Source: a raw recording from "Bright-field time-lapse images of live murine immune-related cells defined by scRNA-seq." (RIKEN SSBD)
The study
The depositors filmed single live mouse cells in bright field, then isolated each with an automated cell picker and profiled it by single-cell RNA sequencing, which gave its type. One set covers three cell lines (T cell, leukemia, hematopoietic progenitor); the other covers primary peripheral blood mononuclear cells (CD4+ T, CD8+ T and B cells).

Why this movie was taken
It is one of many single-cell recordings pairing label-free images with a sequencing-defined type; it was not chosen for any event and may be uneventful. It shows one primary CD4+ T cell. Nikon Ti2-E inverted microscope, 20x objective, one focal plane, greyscale transmitted light; there is no reporter, and brightness is optical contrast that depends on focus. 30 frames, 1 min apart, 0 to 29 min. The field is a 32 x 32 µm crop, enlarged 4x (bicubic) from 100 x 100 px to 0.08 µm per pixel, with fixed contrast and no frames dropped or averaged; the enlargement adds no real detail. The crop appears re-centred on the cell in each frame (inferred), so travel across the dish cannot be read. No treatment or stimulus is recorded; medium, temperature and substrate are unknown.

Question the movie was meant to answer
What do the shape, outline and internal bright-field texture of this cell look like over half an hour, and do they change?

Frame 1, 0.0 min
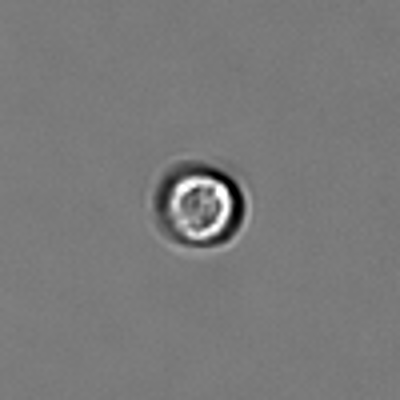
This CD4+ T cell is rounded and unpolarised, as a quiescent, unattached lymphocyte usually is. Its nearly circular outline is about 7 µm across to the outer edge of the dark rim, within the range of a small resting mouse T cell and without the enlargement of a growing blast. In such cells a nucleus packed with condensed chromatin fills most of the volume, leaving a thin shell of cytoplasm with a few mitochondria and vesicles. Cortical actin, linked to the membrane by ERM proteins, and myosin tension keep the cell round and carry short microvilli, too fine to resolve here. Chemokine or antigen-receptor signals would loosen that cortex and let actin push out a leading edge, with a uropod behind.

The cell shows no lamellipodium, uropod or bleb, and its smooth, unbroken rim suggests an intact membrane, though one frame cannot prove viability. The mottled centre probably combines clumped chromatin with organelles above or below it; the bright and dark rings are largely refraction by a near-spherical cell and do not mark the nuclear envelope. The rim is darker on one side, which could reflect slight tilt or uneven thickness. With no recorded stimulus, the movie asks whether this resting shape and texture hold for half an hour.

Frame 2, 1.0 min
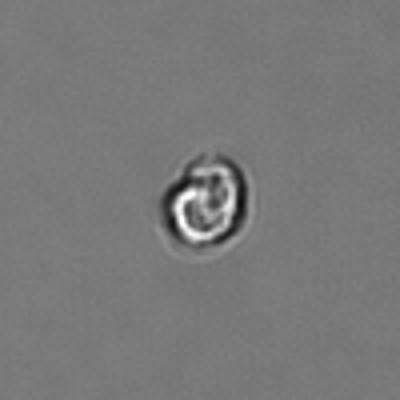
The CD4+ T cell has broken its round symmetry within a minute. It now has a broad lobe set off from a rounder body by a notch on one flank, while the opposite flank stays smooth. This one-sided indentation probably reflects uneven cortical tension: actomyosin contracts at the notch, and the lobe expands by actin-driven protrusion or by pressure-driven blebbing where the cortex is weaker. Overall size has barely changed, so the cell appears to be redistributing its contents, not swelling.

Dark spots lie within the lobe and near its base, so it is not a clear, organelle-free bleb; organelles or part of the nucleus may have moved into it, though bright field cannot identify them. The outer rim fades at the lobe's tip, more likely from a thinner or out-of-focus edge than a membrane break. Rotation of an already lopsided cell could contribute. The earlier quiescent, unpolarised reading therefore described only that moment; this change does not by itself show activation or migration.

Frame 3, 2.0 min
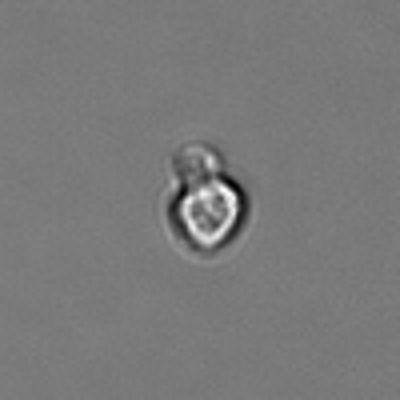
The CD4+ T cell is now clearly polarised: it has pushed a rounded lobe about 4 µm wide out of the end where the rim had faded, lengthening from about 7.5 to 9 µm. A neck pinches both flanks, and the main body has narrowed and tapers at the opposite end. Actomyosin contraction there could squeeze cytoplasm forward, inflating the lobe as a bleb where cortex and membrane are weakly coupled; Arp2/3-driven actin growth could give a similar pseudopod. One-minute sampling cannot separate them.

The lobe's weak contrast suggests that it is thinner or less dense, though it may also lie out of focus. Its faint mottling means it is not clear cytosol alone. The dense body probably still holds the nucleus, so the earlier suggestion that part of it had entered the lobe now looks less likely. Rotation alone is also a weaker explanation. The lobe could be a leading edge or a uropod, because direction of travel cannot be read.

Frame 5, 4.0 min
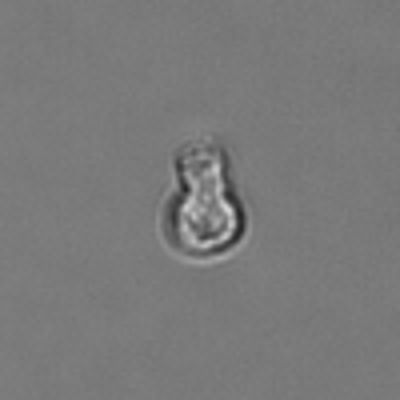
The CD4+ T cell keeps its front-back axis but rebuilds the protrusion instead of steadily enlarging it. At 3 min the lobe is smaller and fainter while the body turns broad and angular. By 4 min a blunt column about 4 µm wide extends from the same end, the opposite end is round again, and the cell is about 9.5 µm long. Partial retraction and regrowth within two minutes suggests cycles of actomyosin contraction and protrusion, although tilting of the lobe out of focus could explain part of the 3 min fading.

The new column has firmer side walls, and its granular texture runs through the neck into the body, so cytoplasm and organelles have probably flowed in. Part of the nucleus may be entering too, so its confinement to the body is less certain. The uneven tip might carry small actin ruffles, which would favour a pseudopod over a smooth bleb. Repeated, localised reshaping without blebs all around fits a motile living cell better than a dying one.

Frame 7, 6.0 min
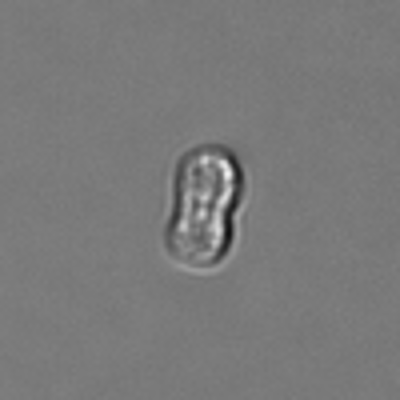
The CD4+ T cell has moved much of its volume out of the old body into its protrusion, after another brief retreat. At 5 min the lobe is short and round on a broad, angular body; a minute later the lobe has widened to about 5.5 µm, the body has narrowed to match, and the cell is about 10 µm long. Myosin-driven contraction of the body probably pushes cytoplasm through the neck while the lobe's cortex yields or grows.

The waist has shifted from about a quarter of the way back from the lobe's tip at 4 min to about 60% of the way back now, as expected if contents passed through it. A constriction that stays fixed to the dish while a cell crawls through it would shift in the same way, but re-centring hides whether that is happening here. Granular texture spans the waist, so the nucleus may be stretched across it, though its edge is not resolved. Tilting may add to the change. The two-lobed outline is unlikely to be cytokinesis: it arose as a filling lobe, without visible mitotic rounding or chromosomes.

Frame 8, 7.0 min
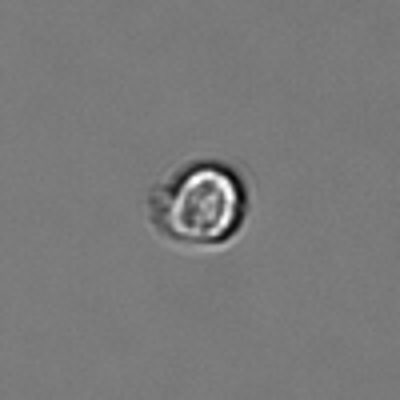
The CD4+ T cell has abandoned its elongated form and gathered most of its contents back into one compact body. Within a minute the waist has vanished and the 10 µm axis has collapsed to a rounded body about 6 to 7 µm across. Actomyosin tension around the cortex probably pulled both ends together as the protrusion lost support. The stronger continuous refraction ring suggests a thicker body, although a focus shift or an elongated cell tipping upright could look similar.

A new faint, mottled protrusion about 2 µm long now projects from one flank, roughly across the old axis. Its low contrast and irregular edge suggest a thin actin-rich ruffle, but a retracting remnant, a uropod or small clustered blebs remain possible. If the cell did not rotate, it has reset its polarity, so the axis noted at 4 min was not lasting. The waist's disappearance into a single body further argues against cytokinesis.

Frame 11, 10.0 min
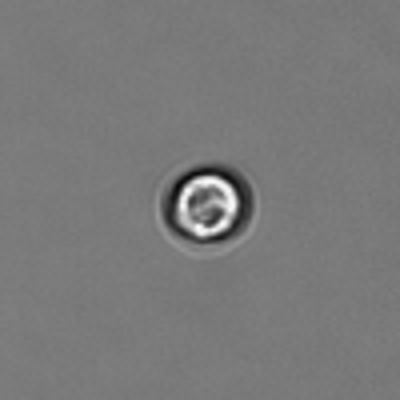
The CD4+ T cell has withdrawn its side protrusion and returned to a nearly round form, after one brief attempt at a new shape. By 8 min the protrusion is gone, leaving a smooth oval about 6 by 7 µm. At 9 min the body tapers to a point at one end, with a faint flap beside it, and by 10 min both have largely been absorbed. The polarity reset proposed at 7 min therefore did not last. Cortical actomyosin tension probably dominates now, with weak protrusions failing to stabilise, as might happen without a sustained cue. Weak adhesion alone is a poorer explanation: naive human CD4+ T cells given the chemokine CCL21 polarise and move even on non-adhesive surfaces (PMC10562802).

The rim is broader and softer on both flanks at 10 min, so a thin skirt of cytoplasm or a defocused edge may remain. The interior changes from a central bright spot to two dark patches split by a bright band; rotation, organelle movement or lensing by a taller cell could explain this, and it does not show a dividing nucleus. An elongated cell seen end-on remains possible.

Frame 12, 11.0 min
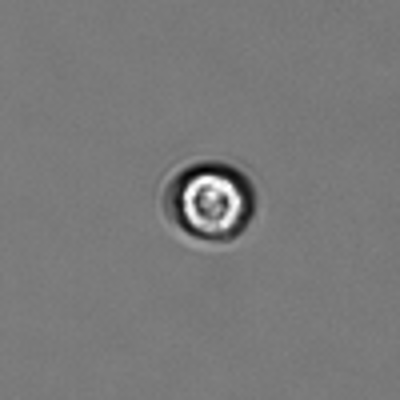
The CD4+ T cell stays rounded, but its edge is still active: the soft margin seen on both flanks at 10 min is now concentrated on one side. A faint crescent extends about 1 µm beyond a compact body roughly 6 µm across, while the opposite flank has sharpened. The cell has probably withdrawn or shifted a thin skirt of cytoplasm, leaving a small actin-rich lamella or shallow bleb on one side. A lobe lying above or below the focal plane, or slight tilting, could give the same crescent. A low corner on the lower rim, away from the crescent, hints at uneven cortical tension but is too slight to call a uropod.

Inside, the two dark patches and their dividing band have given way to a mottled bright centre within a darker ring. Such rapid reversal fits rotation, organelle movement or changing lensing, and further weakens any reading of a dividing nucleus. Cortical contraction still appears to outweigh protrusion, with no stable front-back axis.

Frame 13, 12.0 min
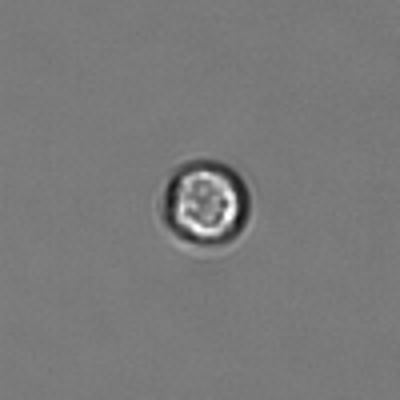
The CD4+ T cell has taken most of its side crescent back into the main body, returning to a nearly circular outline about 7 µm across, close to its starting size. Only a trace of soft margin remains on the crescent's flank, and the corner on the lower rim has smoothed out. Cortical actomyosin tension probably drew the thin cytoplasm in and evened out the surface. That flank is still slightly flattened, so tension may not yet be uniform.

The compact body has widened by about half a micron as its inner bright ring has thinned and the interior has become broader and more finely mottled. Returned cytoplasm and some relaxation into a flatter shape could both contribute, but a small focus shift could do the same, so this is not evidence of swelling. A distinct dark spot near the flank opposite the former crescent may be an organelle or a chromatin clump. The cell has rounded up again without settling on a front.

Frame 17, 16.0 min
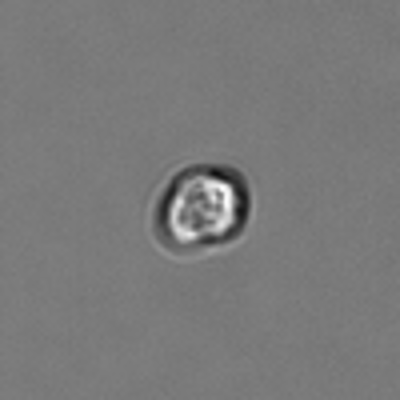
The CD4+ T cell has started protruding again after several minutes of nearly round shape. At 13 min its rim opens at one corner beside a faint tag, which is gone by 14 min; at 15 min a pale margin spreads along the same general side. By 16 min that margin is a broad lobe about 1 µm deep at one end, next to a shallow indentation, and the body has become angular and stretched to roughly 8 µm. Actomyosin has probably tightened the cortex at the indentation while actin growth or pressure pushes out the weaker cortex beside it, much as at 1 min, though tilting could shift the margin too.

The granular interior reaches the base of the lobe but does not fill it, so the lobe is probably mostly thin cytoplasm, with the nucleus still in the body. The rounding at 12 min was therefore a pause, not a lasting return to rest. Whether this lobe will fill or be withdrawn is not yet clear.

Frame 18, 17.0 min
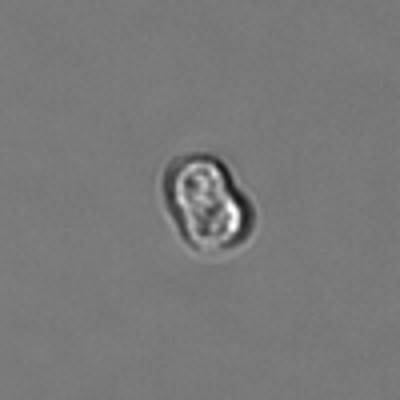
The CD4+ T cell has reshaped its whole body instead of simply enlarging the 16 min lobe. It is now a bilobed form about 8.5 to 9 µm long and 5.5 to 6 µm wide, with a clear but shallow notch on one flank and barely a dip opposite. The notch indents the outer rim by only about 0.3 µm, though it bends the inner bright ring more. Actomyosin contraction along the flanks has probably narrowed the whole body and drawn it out lengthwise, with extra tension or bending at the notch, while the pale lobe was withdrawn or absorbed. The notch lies on a different flank from the earlier indentation, so either contraction has moved or the cell has rotated.

The granular interior runs without a break past the notch, suggesting that organelles, and perhaps the nucleus, span both lobes. The cell narrows so little there that strong squeezing need not be involved. This partly recalls the form at 6 min and again offers no sign of division. The rim opens at one end beside a thin pale margin, where the cortex may be weak or protruding; a broader soft margin flanks the other lobe. Either end could therefore be the front, and tilt or focus may contribute to both margins.

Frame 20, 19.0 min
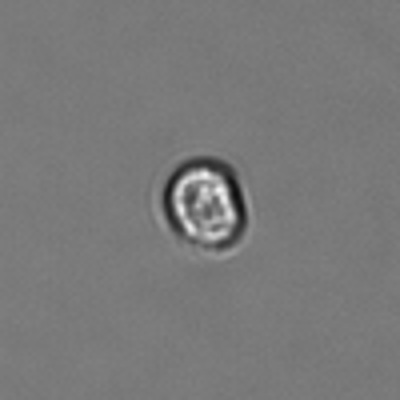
The CD4+ T cell has pulled its bilobed body back into a compact oval, passing through a brief wedge shape. By 18 min the notch had flattened into a straight flank, and the lobe beside it had drawn out to a pointed corner with a broken rim and grainy texture. That corner could be a thin, ruffling actin-rich protrusion or a uropod-like tip left as the lobe contracted. A minute later it is gone, and the cell measures about 6.5 by 8 µm.

Cortical actomyosin tension probably gathered both lobes together, as at 7 min, although partial tipping could also shorten the outline. The stronger, more continuous refraction ring fits a thicker body or a focus change. The flank that held the notch remains flattened, and a faint margin persists where the rim thins at one end, so the cortex is still uneven. The notched form at 17 min was therefore transient, and the return to one body again argues against division.

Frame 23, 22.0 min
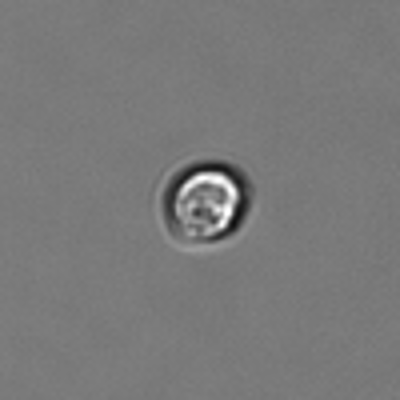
The CD4+ T cell has finished rounding up, then begun to lose that symmetry at one corner without pushing out a real lobe. By 20 min the flattened flank has filled out and the outline is nearly circular, about 7 µm across, as expected if cortical actomyosin tension evened out. At 21 min a softer, wider margin surrounds a compact centre and the rim thins at one corner, suggesting a thin skirt of cytoplasm, though defocus could also broaden it.

By 22 min that gap has closed and a different corner has weakened: the rim fades there, the inner bright ring opens, and granular texture with a dark spot lies close to the edge. Organelles may have shifted toward a locally thinner or softer cortex, which could precede a new protrusion, but tilt or rotation could also relocate the gap. The cell remains compact and without a stable front, in another pause like that at 12 min.

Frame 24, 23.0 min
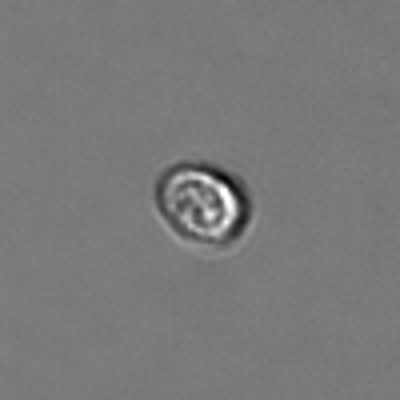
The CD4+ T cell has elongated into a smooth oval, roughly 8 by 6.5 µm, and the weak corner seen at 22 min has closed without pushing out a lobe. The rim there is joined again only by a thin, faint line, and the nearly straight flank beside it stays much weaker than the opposite side. The soft region has therefore spread along that flank and one end instead of fully recovering. Cortical actomyosin has probably tightened across the oval's short axis and pushed the contents toward both ends. Rolling of an already oval cell, or tilt that lifts the faint side out of focus, could give the same outline and uneven rim. Neither end shows a clear front or uropod.

The interior now has several dark patches separated by bright bands, inside a ring that is strong on one side and faint on the other. Clumped chromatin in a resting lymphocyte nucleus could produce this pattern, with organelles and lensing contributing. Because the patches rearranged within a minute, rotation or a focus shift is more likely than a change in chromatin itself.

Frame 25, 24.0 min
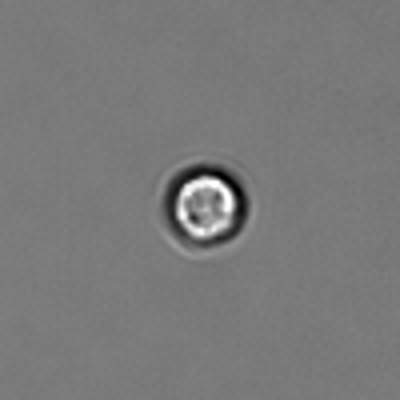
The CD4+ T cell has rounded up again, drawing in its long axis and filling out its short one to become nearly circular, about 7 µm across. The flank that was straight at 23 min is now curved. Cortical actomyosin tension has probably evened out around the cell, pulling the two ends together while the contents spread sideways. Rotation could do much of this too. If the oval was about 7 µm deep, it would have nearly the same volume as a 7 µm sphere, and turning it obliquely could show a near-circular outline, so one focal plane cannot prove that the cell itself became round.

The rim is thicker and darker all round and the inner ring brighter, as expected of a taller, more spherical cell or one shifted in focus. The branching dark patches have given way to a greyer centre with a dark spot near one flank, which supports reading that pattern as view-dependent, not a change in chromatin. No lobe or uropod is visible, and the 23 min axis did not last.

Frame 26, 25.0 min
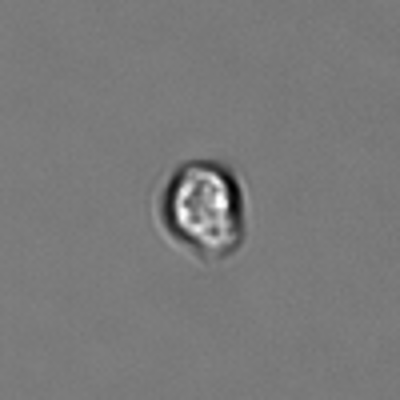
The CD4+ T cell has broken symmetry again, drawing out one tapered end while the other stays rounded. It has lengthened from about 7 to 8 µm and narrowed to a little over 6 µm, so it is mostly redistributing its contents. One flank has straightened toward the tapered end, where the dark rim fades and opens at the tip. Actomyosin has probably tightened the sides and pushed cytoplasm toward a weaker cortex there, as at 1 and 16 min.

The granular interior, including a distinct dark spot, now reaches close to that opening, and the inner ring has broken up beside it. Organelles have therefore probably moved into the tapered end, so it is not a clear bleb; whether the nucleus followed is unresolved. The end could be an early pseudopod or a uropod-like tip, and tilt could explain part of the faded rim. The similar weak corner at 22 min closed within a minute, so this one may not last either.

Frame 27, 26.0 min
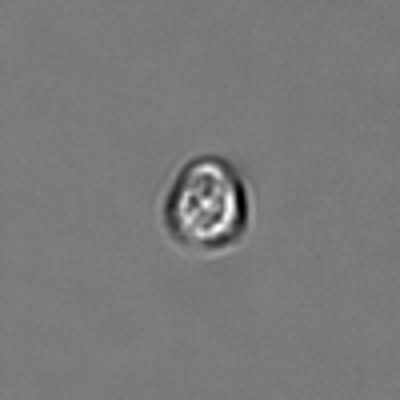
The CD4+ T cell has reversed its taper within a minute. The drawn-out end seen at 25 min has pulled back into a broad, blunt base, while the previously rounded end has narrowed. The cell is now egg-shaped, about 7.5 µm long and 6.5 µm wide, so it has shortened slightly and filled out at the old tip. Actomyosin tension probably retracted that weak end while contraction nearer the other end squeezed contents toward the base; nearly straight flanks and a slight shoulder on one side fit this. Rolling of a lopsided cell could also contribute.

The rim has mostly closed across the old opening, but a small gap remains toward one side of the base, where the inner ring also breaks, so the cortex there may still be thin or soft. The dark spot near the old tip is no longer distinct, and dark patches now surround a bright central spot, another rearrangement fast enough to suggest rotation, organelle movement or changed lensing. As at 22 min, the weak end did not become a lasting protrusion.

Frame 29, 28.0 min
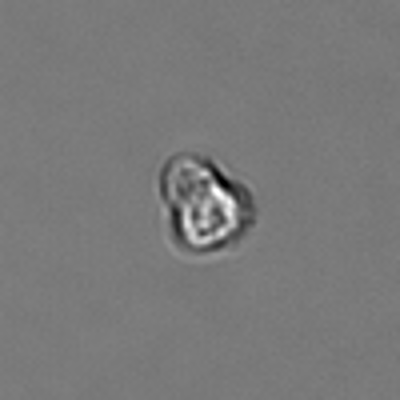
The CD4+ T cell has broken out of its compact phase and is now protruding at two sites at once. At 27 min it is still a single body, skewed toward its narrower end, with a slight tag at the rim gap in its base. By 28 min that gap has closed, and the narrow end has become a rounded lobe about 5 µm wide, set off by a notch on one flank; the cell is now about 8.5 µm long. Actomyosin probably tightened at the notch and pushed contents into the lobe, whose granular texture continues into the body, so it is not a clear bleb.

A second protrusion, faint and uneven-edged, extends about 1.5 µm from the flank opposite the notch. It is probably a thin actin-rich ruffle, as at 7 min, though small blebs or a uropod remain possible. The rim gap noted at 26 min did not predict where the lobe formed, so such gaps are weak evidence of soft cortex. Competing protrusions suggest that no single front dominates, though rolling may contribute.

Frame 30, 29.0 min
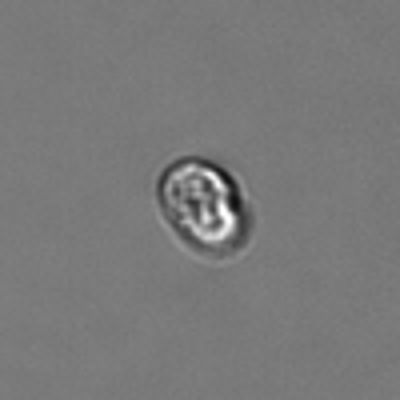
The CD4+ T cell has merged its lobe and body into one smooth oval, about 9 by 6.5 µm. The notch is gone, the former lobe has broadened and gained a firm rim, and granular texture fills the space where they met. Actomyosin tension at the notch has probably relaxed, letting contents spread between lobe and body.

The uneven side protrusion has given way to a soft margin about 1 µm deep around the old body's end, starting at a slight indentation in the inner bright ring. The ruffle may have spread into a thin cytoplasmic skirt, or been withdrawn as another formed; tilt or defocus could also broaden this edge. The competition seen at 28 min has become one lopsided margin, but the last frame cannot show whether it becomes a front.

Over half an hour, this cell repeatedly elongated, protruded and rounded up without a lasting axis, and its internal texture changed with its shape. It neither divided nor visibly disintegrated. Whether it crawled or was activated remains unknown.

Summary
A small CD4+ T cell holds its shape by balancing cortical actomyosin tension against actin-driven or pressure-driven protrusion. This cell was round and about 7 µm across at 0 min, but indented within a minute and pushed out a lobe by 2 min. Partial retreats at 3 and 5 min interrupted that growth. By 6 min much of its volume had apparently passed through a waist into the lobe, and the cell was about 10 µm long.

At 7 min it collapsed into a compact body with a thin side protrusion, then stayed mostly rounded, with small edge changes, until about 14 min. A new margin formed at 15 to 16 min, a shallowly notched, bilobed form at 17 min, and a round cell again by 20 min. Brief oval and tapered shapes followed, with rounding at 24 min. Two protrusions appeared at 28 min, and the cell ended as a 9 µm oval with a soft margin. Contraction and protrusion probably alternated in dominance, and neither fixed a lasting front.

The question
The shape and outline clearly change. The cell moves repeatedly between a smooth, nearly round form (0, 12, 20 and 24 min) and elongated, lobed or ruffled forms (2 to 7, 16 to 17 and 28 to 29 min). A B cell from the same set stayed round for its whole half hour, so such reshaping is not inherent to the imaging. The texture also changes: round stages show a strong, complete refraction ring around a mottled centre, while elongated stages usually show a weaker, broken or drawn-out ring and granules spread along the axis.

The movie answers the question clearly for outline and only partly for texture. The round B cell's interior pattern also changed from minute to minute, so texture can change without reshaping. With one focal plane and no label, organelle or nuclear movement cannot be separated from rotation, tilt or focus. Re-centring also hides crawling, and one cell cannot represent its type.

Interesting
1. The cell alternates between active and rounded phases lasting several minutes. This could mean an excitable actomyosin cortex that lacks a stabilising cue. In other work, some naive human CD4+ T cells meeting serum polarised on the spot for a few minutes, whereas CCL21 gave sustained migration, even without adhesion (PMC10562802). Confidence is high for the alternation and low for the cause. Imaging every few seconds, with and without serum, chemokine and ICAM-1, or with a myosin II inhibitor, would test it. Arp2/3 inhibition would be harder to read, because partial Arp3 loss itself makes T cells bleb (PMC7028084).

2. Granular contents span the waist at 6 min, which is about 5 µm wide, and the neck of about 4 µm at 4 min. The nucleus may be squeezing through, which could limit how fast the cell changes shape. The shallow notch at 17 min is weaker evidence, since the cell hardly narrows there. Confidence is low because no nuclear edge is resolved. A live DNA dye with three-dimensional imaging would show it.

3. Protrusions differ: broad lobes that can fill with granular contents (6 and 28 min), a smooth pale margin (16 min), and faint, uneven side extensions (7 and 28 min). They may be distinct structures, such as blebs and actin ruffles, or stages of one process. In Arp3-depleted T cells, blebs about 3 µm wide grow in about 19 s and retract in about 32 s (PMC7028084), so a whole bleb could come and go between these frames, and the lobe seen at every minute from 2 to 6 min outlasts a single such bleb unless it was renewed. Confidence is moderate for the difference and low for identity. F-actin and membrane reporters, filmed every few seconds, could distinguish them, since new blebs initially lack filamentous actin (PMC3989058).

